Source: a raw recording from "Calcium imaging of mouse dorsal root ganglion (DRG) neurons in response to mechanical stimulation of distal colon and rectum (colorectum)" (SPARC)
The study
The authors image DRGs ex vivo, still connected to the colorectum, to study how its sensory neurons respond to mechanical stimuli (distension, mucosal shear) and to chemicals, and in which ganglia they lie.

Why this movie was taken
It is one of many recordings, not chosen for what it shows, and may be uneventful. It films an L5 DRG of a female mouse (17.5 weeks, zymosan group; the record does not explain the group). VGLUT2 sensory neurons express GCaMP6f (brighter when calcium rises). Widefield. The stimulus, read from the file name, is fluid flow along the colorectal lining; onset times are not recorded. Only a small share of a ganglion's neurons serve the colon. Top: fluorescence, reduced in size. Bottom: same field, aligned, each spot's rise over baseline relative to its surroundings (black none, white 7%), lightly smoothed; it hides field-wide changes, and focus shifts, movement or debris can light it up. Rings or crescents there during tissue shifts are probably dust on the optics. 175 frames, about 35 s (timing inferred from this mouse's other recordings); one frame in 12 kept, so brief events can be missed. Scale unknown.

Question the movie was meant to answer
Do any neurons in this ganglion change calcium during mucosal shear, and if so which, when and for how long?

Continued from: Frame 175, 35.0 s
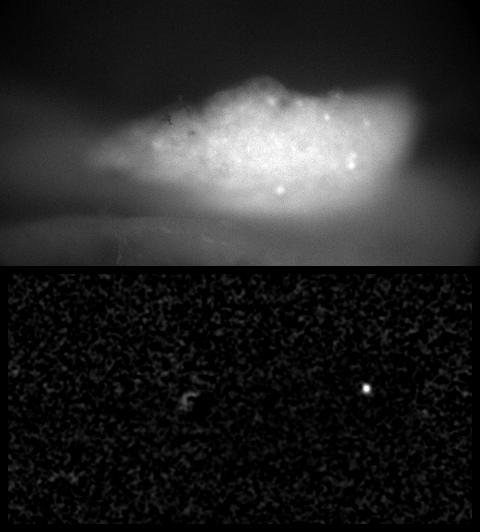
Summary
Sensory neurons in this ganglion can report distant events through their somata: deformed endings in the gut wall can fire spikes, spikes reaching the soma probably admit calcium, and GCaMP6f brightens. Here almost all detectable neurons stayed quiet. One near the tapered end began responding at 3.6 s, climbed in two steps to about 29% above adjacent tissue by 5.2 s, fell to about 4% at 9.9 s, rose again to about 27% near 12.3 s and cleared by 19.1 s. Its long plateaus suggest sustained firing, with entry balancing clearance. The same cell gave a brief, weak third rise (27.8–29.3 s, about 4%).

A weaker neighbour of that cell rose from 6.6 s to about 5% at 9.7 s and was gone by 10.9 s; still fainter flickers there before 6 s are uncertain. A neuron at the blunt end gave shorter responses: about 22.1–25.8 s (6%), then from 29.4 s to 9% near 32 s, a lull near 33.4 s, and a climb to about 12% at 35.0 s, where recording ends. A central speck (25.3–26.6 s, under 2%) is a possible fourth responder. Crescents and paired gains and losses were probably tissue rocking.

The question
Yes, calcium changed in two neurons strongly and in a third weakly, but the movie answers only partly, because their link to shear is untested. The tapered-end cell was elevated for about 15 s, from 3.6 to just before 19.1 s, with an incomplete dip near 9.9 s (frames at 4.2 and 15.9 s), and again for about 1.5 s near 28.6 s. Its neighbour was elevated for about 4 s, ending near 10.9 s (frame at 8.9 s). The blunt-end cell was elevated for about 4 s around 24.3 s (nearly gone at 25.5 s) and from 29.4 s to the end (35.0 s), so its last duration is unknown. Shear is not a safe default explanation: in a comparable pelvic-nerve preparation under 1% of colorectal neurons lay in L5, and none of those answered shear (PMC6513768), although this mouse's zymosan group and intact pathways may differ. In another shear recording of the same ganglion, the two strong cells' places stay silent while other neurons fire, but it may be focused at another depth. Without stimulus times, spontaneous firing or gut movement could explain all the responses. Deep or sparsely firing cells could be missed.

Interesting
1. The active neurons differ in pattern and timing: plateaus lasting seconds at the tapered end, shorter bursts at the blunt end, and a neighbour that peaks as the first cell reaches its low point and stops as it restarts. They may have different adaptation, thresholds or receptive sites, or independent spontaneous activity. The difference is clear here, its cause unknown, and the exchange was seen once. Repeated timed shear, no-flow controls and focal probing of the mucosa would test this.

2. The blunt-end cell's peaks grew from about 6% to 9% and then at least 12%, while the tapered-end cell's fell from 29% to 27% and then 4%. Growth could reflect sensitisation, growing drive or calcium summing across bursts, since the last climb began before calcium had cleared. I am fairly sure of the growth, not of its cause. Identical timed pulses, with and without inflammation, would help.

3. Calcium fell more slowly after the tapered-end cell's long second response (halving every 0.8–0.9 s) than after its own brief third one (about 0.5 s) or the blunt-end cell's first burst (about 0.45 s). In other DRG neurons decay lengthens with the number of spikes (PMC6709205), so a larger load may suffice; mitochondrial handling, saturated clearance or residual spikes could add to it. Confidence is moderate, because the brief responses are faint and coarsely sampled. Trains of set length, with spikes recorded and mitochondrial uptake blocked, would separate these.

